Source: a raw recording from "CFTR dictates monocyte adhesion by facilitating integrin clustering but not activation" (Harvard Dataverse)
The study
The authors ask how CFTR, the channel mutated in cystic fibrosis, affects monocyte adhesion and integrins. Flow-chamber recordings were made on three experiment days, with or without the chemokine CCL2 and with 0, 10 or 50 µM CFTR inhibitor.

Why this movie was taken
It is one of many fields in the collection, from the condition without inhibitor and without CCL2 (the latter inferred from folder and sheet labels), recorded on 2022-09-14. 'Adherence' names the assay, not what each cell does. The monocytes' source is not recorded for this assay. The paper describes a chamber coated with P-selectin and ICAM-1; shear stress and time since perfusion began are unknown. Single-panel transmitted light with DIC-like relief, no fluorescence; integrins are not labelled. Dark bands at top and bottom appear to be the channel walls. Flow runs right to left (inferred). 512 x 512 px, about 0.97 µm per pixel (inferred); 30 raw frames, 0.1 s apart (inferred), 0 to 2.9 s, with fixed contrast and no registration or shading correction. So short a clip cannot show slow changes.

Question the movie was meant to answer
Under flow, without CCL2 or CFTR inhibitor, how do monocytes behave at the coated surface, and do any stay in place over the clip?

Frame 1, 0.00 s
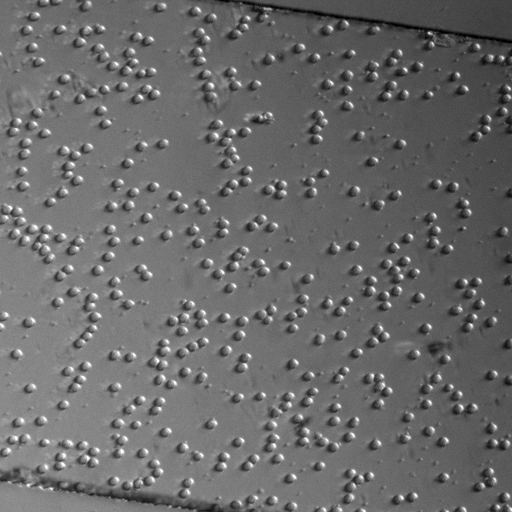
Monocytes meet here the same two classes of molecule that catch them on an inflamed vessel wall, coated on the chamber floor. In other work, PSGL-1 on the monocyte binds P-selectin through bonds that form and break quickly, so the cell tethers and rolls. Its β2 integrins, such as LFA-1, stop it on ICAM-1 only once they shift to a high-affinity shape. CCL2 normally drives that shift through CCR2, and the study asks whether CFTR also influences it. With neither CCL2 nor inhibitor, this field probes baseline adhesion: whether selectin bonds and any already active integrin can hold cells in place.

Several hundred cells already lie at the surface between the walls, so much accumulation preceded the clip. Nearly all are round, about 10 µm across and similarly focused, with no obvious flattening or broad protrusions, as expected of monocytes that are tethered, rolling or recently arrested rather than spread and crawling. Many sit in short chains and clusters; attached cells may have helped capture others, through L-selectin–PSGL-1 contacts or by disturbing local flow, though uneven coating could do the same. A single frame cannot separate firm arrest from slow rolling; displacement along the flow will.

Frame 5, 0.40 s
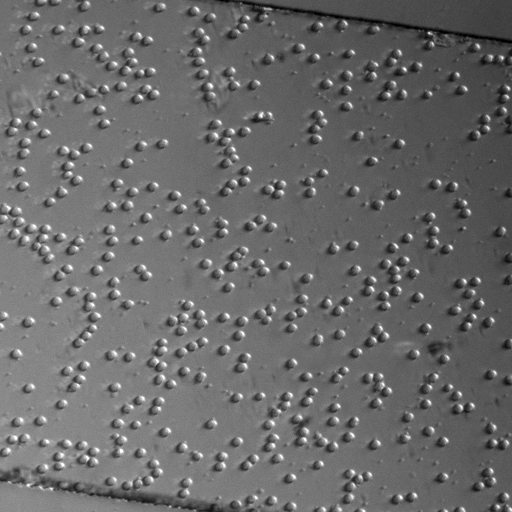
Nearly all the monocytes creep along the channel rather than standing still, which suggests slow rolling with selectin bonds bearing much of the load. Marks on the chamber floor and debris along the wall stay fixed while a typical cell advances about 0.7 µm in 0.4 s, close to 2 µm/s; rotation is not resolved, so rolling is inferred from the steady advance. A few cells cover 2 to 3 µm. In other work, rolling continues because P-selectin–PSGL-1 bonds break at the cell's rear as new ones form at its front.

One cell near the upper wall does something different: it barely moves for 0.2 s, then blurs and stops about one cell diameter downstream by 0.4 s, while its neighbour stays put. Its load-bearing bonds probably failed together and new ones caught it. That unevenness between neighbours argues against stage drift and probably reflects differing numbers of bonds or local ligand density.

About a tenth of the cells move less than 0.3 µm. They may be held by already active integrin, or be between rolling steps: 0.4 s cannot distinguish arrest from a pause. The clusters persist, and I see no clear detachment or new capture.

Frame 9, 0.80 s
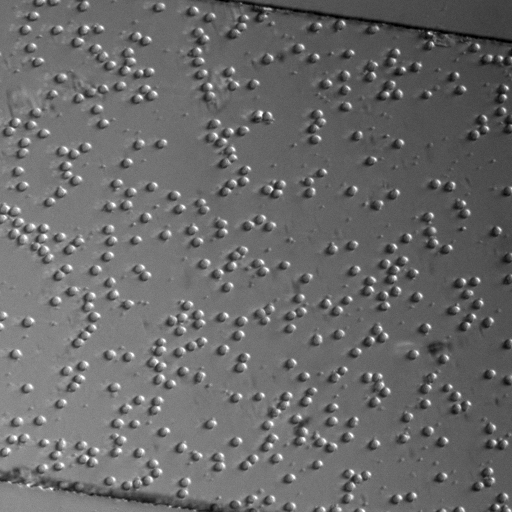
Creeping continues, and another monocyte shows that it can advance in jumps, as expected if load passes between a few short-lived bonds. In a group close to the lower wall, that cell blurs and moves nearly 4 µm downstream over 0.2 s, then advances only about 1 µm over the next 0.2 s. The likely cause is that its load-bearing P-selectin–PSGL-1 bonds failed and flow carried it until new bonds caught it; in neutrophils rolling on P-selectin, breakage of a single load-bearing membrane tether gives just such a forward microjump (PMC4928115). A brief release from a neighbouring cell would look similar. Its outline is more elongated afterward, so it may have turned or deformed.

Elsewhere, scattered cells shift about 3 to 4 µm over 0.4 s while close neighbours move less than 1 µm, so the unevenness persists. Cells that paused earlier are mostly moving again: by now only a handful remain within 0.3 µm of where they began. Most apparent stops were therefore pauses in slow rolling, and candidates for integrin-held arrest are already few. Most clusters stay together, and I see no clear detachment or new capture.

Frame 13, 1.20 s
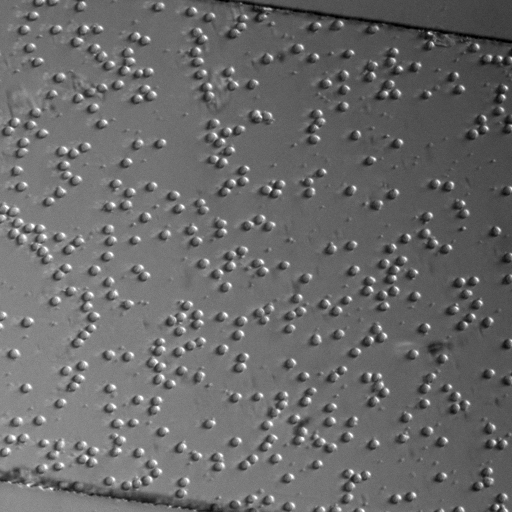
One monocyte near the lower wall briefly loses its hold and is caught again, showing how little separates slow rolling from drifting in the stream. It leaves its loose group and covers about 10 µm in the first 0.1 s, blurred by its speed. It then moves about 5 µm, then 1 µm, and shows no resolvable displacement in the last 0.1 s. Probably its last few P-selectin–PSGL-1 bonds failed together, and new bonds then braked it. Recapture by integrin is possible, but so brief a stop cannot show it.

The sprint also puts near-wall flow at roughly 100 µm/s or more, so cells creeping at about 2 µm/s are strongly restrained. A nearby monocyte makes a smaller jump of about 4 µm late in the interval. In a chain nearer the upper wall, one cell slips past the neighbour just downstream and stops on that neighbour's far side, touching it, about 18 µm from where it began. It may have pivoted on cell contact, settled in the slower flow behind its neighbour, or simply formed new floor bonds there. Most other cells creep on, so failure seems local to each cell's bonds.

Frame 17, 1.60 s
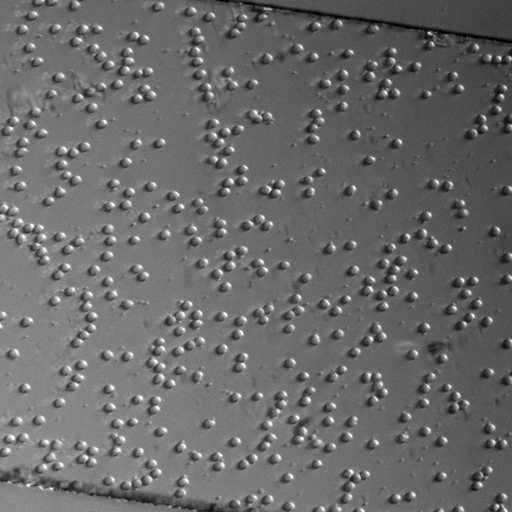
Monocytes keep moving intermittently, as expected if different cells lose and regain their load-bearing bonds at different moments. In a group of three toward the lower, far upstream part of the field, one cell hops about 10 µm, partly across the flow, and settles between its two neighbours on their downstream side. The neighbours may have deflected and braked it. A sideways hop could also be a pivot about a new anchor: rolling neutrophils swing this way when an off-centre tether takes the load (PMC4928115). New P-selectin–PSGL-1 bonds could explain the stop in either case.

In the lower part of the chamber, another monocyte creeps only about 1 µm until 1.5 s, then shifts about 2 µm and blurs in the last 0.1 s. It has probably just begun to slip, and whether it is recaptured is not yet visible.

Elsewhere, one cell toward the upper wall advances about 6 µm and scattered others about 3 µm, while most move 1 µm or less. The cell that slipped late was not arrested beforehand; it had been creeping at a few µm/s, so its slip looks like a roller running short of bonds rather than failure of an integrin-held stop.

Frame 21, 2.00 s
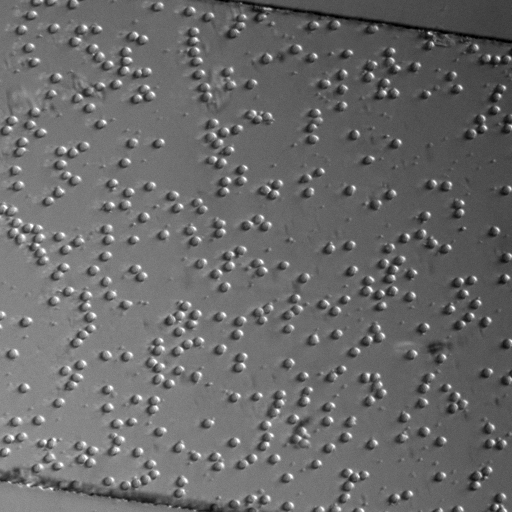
The monocyte that began slipping in the lower part of the chamber is caught again, completing another cycle of release and recapture. It covers about 9 µm in the first 0.1 s and comes up against a pair of cells. Over the next 0.3 s it then creeps only about 3 µm, staying beside them. The pair probably helped stop it, by blocking its path or through L-selectin–PSGL-1 contact, and new bonds to floor P-selectin could now share the load. One of the pair moves about 2 µm over the interval and the other under 1 µm, so neither is dislodged. This suggests how loose clusters could grow as released cells lodge against slower ones.

Elsewhere, scattered cells roll 3 to 4 µm while most move 1 µm or less. About a tenth, including several in the central clusters, move less than 0.3 µm in this interval, yet nearly all of these have travelled 1 to 4 µm since the clip began. They are pausing rollers rather than arrested cells. Only four of about 340 tracked cells remain within 1 µm of their starting places, so baseline integrin arrest, if present, is rare. Partly active integrin could still slow the rest: in other work, activated β2 integrins slow rolling by binding ICAM-1 (PMC9692129).

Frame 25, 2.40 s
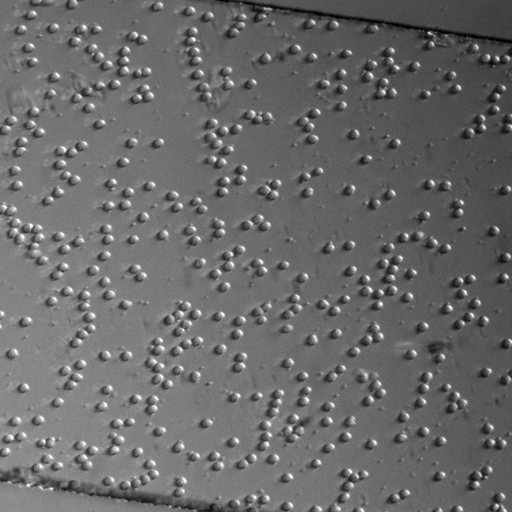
Adhesion keeps failing one or two cells at a time, and being caught by a slower neighbour proves only a brief hold. In the lower part of the chamber, the trio formed when a slipping monocyte came to rest against a pair breaks up again. At least one cell, probably two, blurs and jumps about 10 to 15 µm, then settles by 2.2 s beside cells slightly downstream, while the third stays put. Cell contact there probably did not anchor the newcomer independently of its floor bonds.

Clusters shuffle elsewhere too. In a central cluster, one monocyte slips about 5 µm over 0.3 s and lodges against a neighbour while the surrounding cells stay put. In a chain nearer the upper wall, another slips about 15 µm in 0.2 s between two neighbours and stops on their downstream side. Membership in a cluster is therefore weak evidence for integrin-held arrest. Another monocyte, toward the downstream lower wall, creeps about 1 µm per 0.1 s, slips about 2 µm by 2.3 s and then nearly stops. A few cells blur at 2.4 s, perhaps starting to slip.

Most monocytes still move 1 µm or less in 0.4 s, the pace of the slow creep seen throughout.

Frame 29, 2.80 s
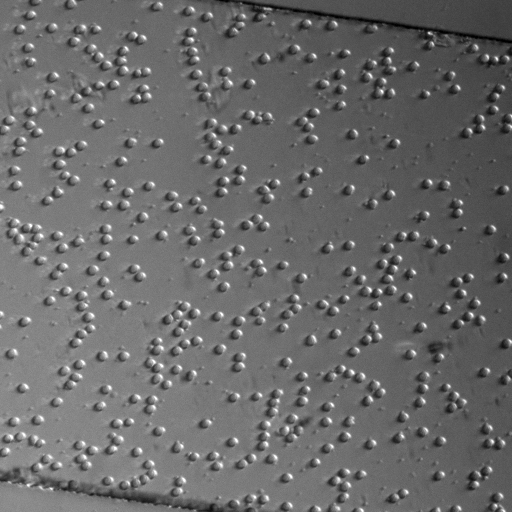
A monocyte that blurred at 2.4 s was indeed slipping, and it travels past its neighbour before being caught. In the lower upstream part of the field, the rear cell of two touching cells arcs around the front one, about 20 µm by 2.5 s, and stops just downstream of it, still touching. The passed cell advances only about 2 µm. Stopping short of a slow pair ahead suggests that fresh P-selectin–PSGL-1 bonds did much of the braking, though contact with the passed cell or slower flow in its shelter could help. The runner then creeps about 5 µm until it touches the pair, forming a chain of four.

Two more cells do the same. By the downstream lower wall, the rear cell of a doublet swings around the front one, about 18 µm between 2.5 and 2.8 s. Far along the lower part of the chamber, another pushes between two neighbours, about 17 µm between 2.5 and 2.7 s. Each neighbour shifts about 2 µm as it passes, so the cells push or pull on one another.

One monocyte has probably been carried out at the downstream edge. Most others creep 2 µm or less. Without CCL2 or inhibitor, the surface retains most cells through slow rolling, with slips caught quickly; only three of about 340 tracked cells have stayed within 1 µm over 2.8 s.

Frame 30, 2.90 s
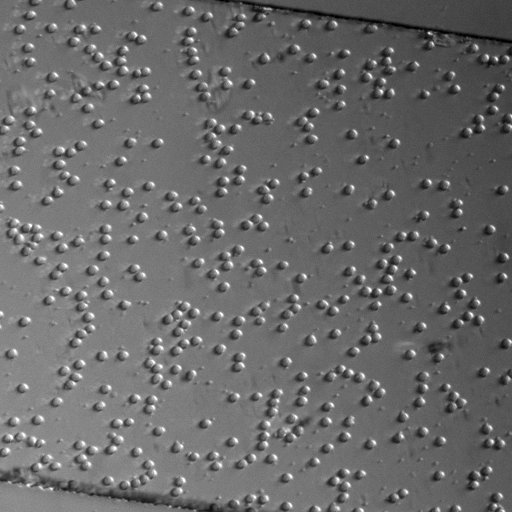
The surface holds almost the whole monocyte population through this last 0.1 s, with local slipping still the exception. In a compact group in the lower part of the chamber, one cell shifts about 4 µm downstream and slightly across the flow, while the cells around it barely move. It pulls away from one neighbour but stays close to another, as if swinging around it. Probably its own floor bonds gave way while cell contact, perhaps L-selectin–PSGL-1, or simple obstruction redirected it. Whether it has been recaptured cannot be seen, because the clip ends here.

Nearly all other cells move well under 1 µm, and I see no clear capture or detachment.

So without CCL2 or inhibitor, almost every monocyte stays at the surface yet almost none stays in place. The typical cell has crept nearly 6 µm in 2.9 s, about 2 µm/s, and about a tenth have gone more than 10 µm, some by slips. Short-lived selectin bonds explain the motion well, and weakly active integrin could help keep it slow. Firm arrest is at most rare here: three of about 340 tracked cells remain within 1 µm, and at least one of them lies against debris. Without an integrin label, the clip cannot divide the load between the two, nor show CFTR's part.

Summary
Monocytes stay at this surface by sharing flow's drag among a few adhesive bonds. In other work, P-selectin–PSGL-1 bonds form and break quickly, allowing rolling, while high-affinity β2 integrin stops cells on ICAM-1. At 0 s several hundred round, unspread cells are already attached. Nearly all creep downstream while floor marks stay fixed. The typical cell covers about 0.7 µm in each 0.4 s and nearly 6 µm by 2.9 s, so it rolls slowly, at about 2 µm/s, rather than standing firm; rotation itself is not resolved.

Bond failure probably causes the faster slips. One cell jumps about 10 µm by 0.4 s, another nearly 4 µm by 0.6 s and another about 10 µm by 0.9 s. One released at 1.5 to 1.7 s stops beside a pair, but that trio breaks up again at 2.1 s. Between 2.4 and 2.8 s three cells slip about 17 to 20 µm past or between their neighbours. Most brake within a few tenths of a second, through presumed new bonds or neighbour contact. One cell probably leaves the field, yet nearly all remain attached.

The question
The movie largely answers this. Without CCL2 or inhibitor, almost all monocytes remain at the surface, but by slow rolling with occasional slips and recapture. Comparing 0.00 with 2.90 s, only three of about 340 tracked cells stay within 1 µm and about ten within 2 µm, including one beside debris at the upper wall and one in the clusters near the downstream edge. Most cells that look still over 0.4 s move later. The few that stay are candidates for integrin arrest, but pauses, trapping or nonspecific sticking remain possible.

In a field from the same day with CCL2, also without inhibitor, about 90% of tracked cells stay within 1 µm while a few still roll past. Arrest is thus easily recognised in this assay, and its near absence here fits baseline selectin rolling. A second field without CCL2 creeps like this one. These are single fields, and this movie says nothing about CFTR.

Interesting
Released monocytes are recaptured quickly. This may mean that they never leave bond-forming distance, perhaps because selectin is dense or membrane tethers persist; neutrophils rolling on P-selectin trail tethers 2 to 30 µm long, and each break gives a forward jump (PMC4928115). I am fairly sure of the braking, unsure of its cause. High-speed imaging of labelled membranes, with selectin or PSGL-1 blocking antibodies and varied P-selectin density, would test it.

Slipping cells often pass around or between neighbours and stop on their downstream side, as at 1.0, 2.2, 2.5 and 2.8 s. Cell contact through L-selectin–PSGL-1, slower flow behind the neighbour, or pivoting on an off-centre tether could do this. The passing and contact are clear, adhesion between cells uncertain. L-selectin blockade, and comparing stopping beside cells with stopping beside inert beads, would separate them.

Neighbouring monocytes creep at clearly different speeds under presumably similar flow. This could reflect cell-to-cell differences in PSGL-1 or partly active integrin, which in other work slows rolling by binding ICAM-1 (PMC9692129), or patchy coating. The difference is clear, its source unknown. Longer tracking with labelled P-selectin and an activation-reporting integrin antibody would show whether speed follows the cell or the place.

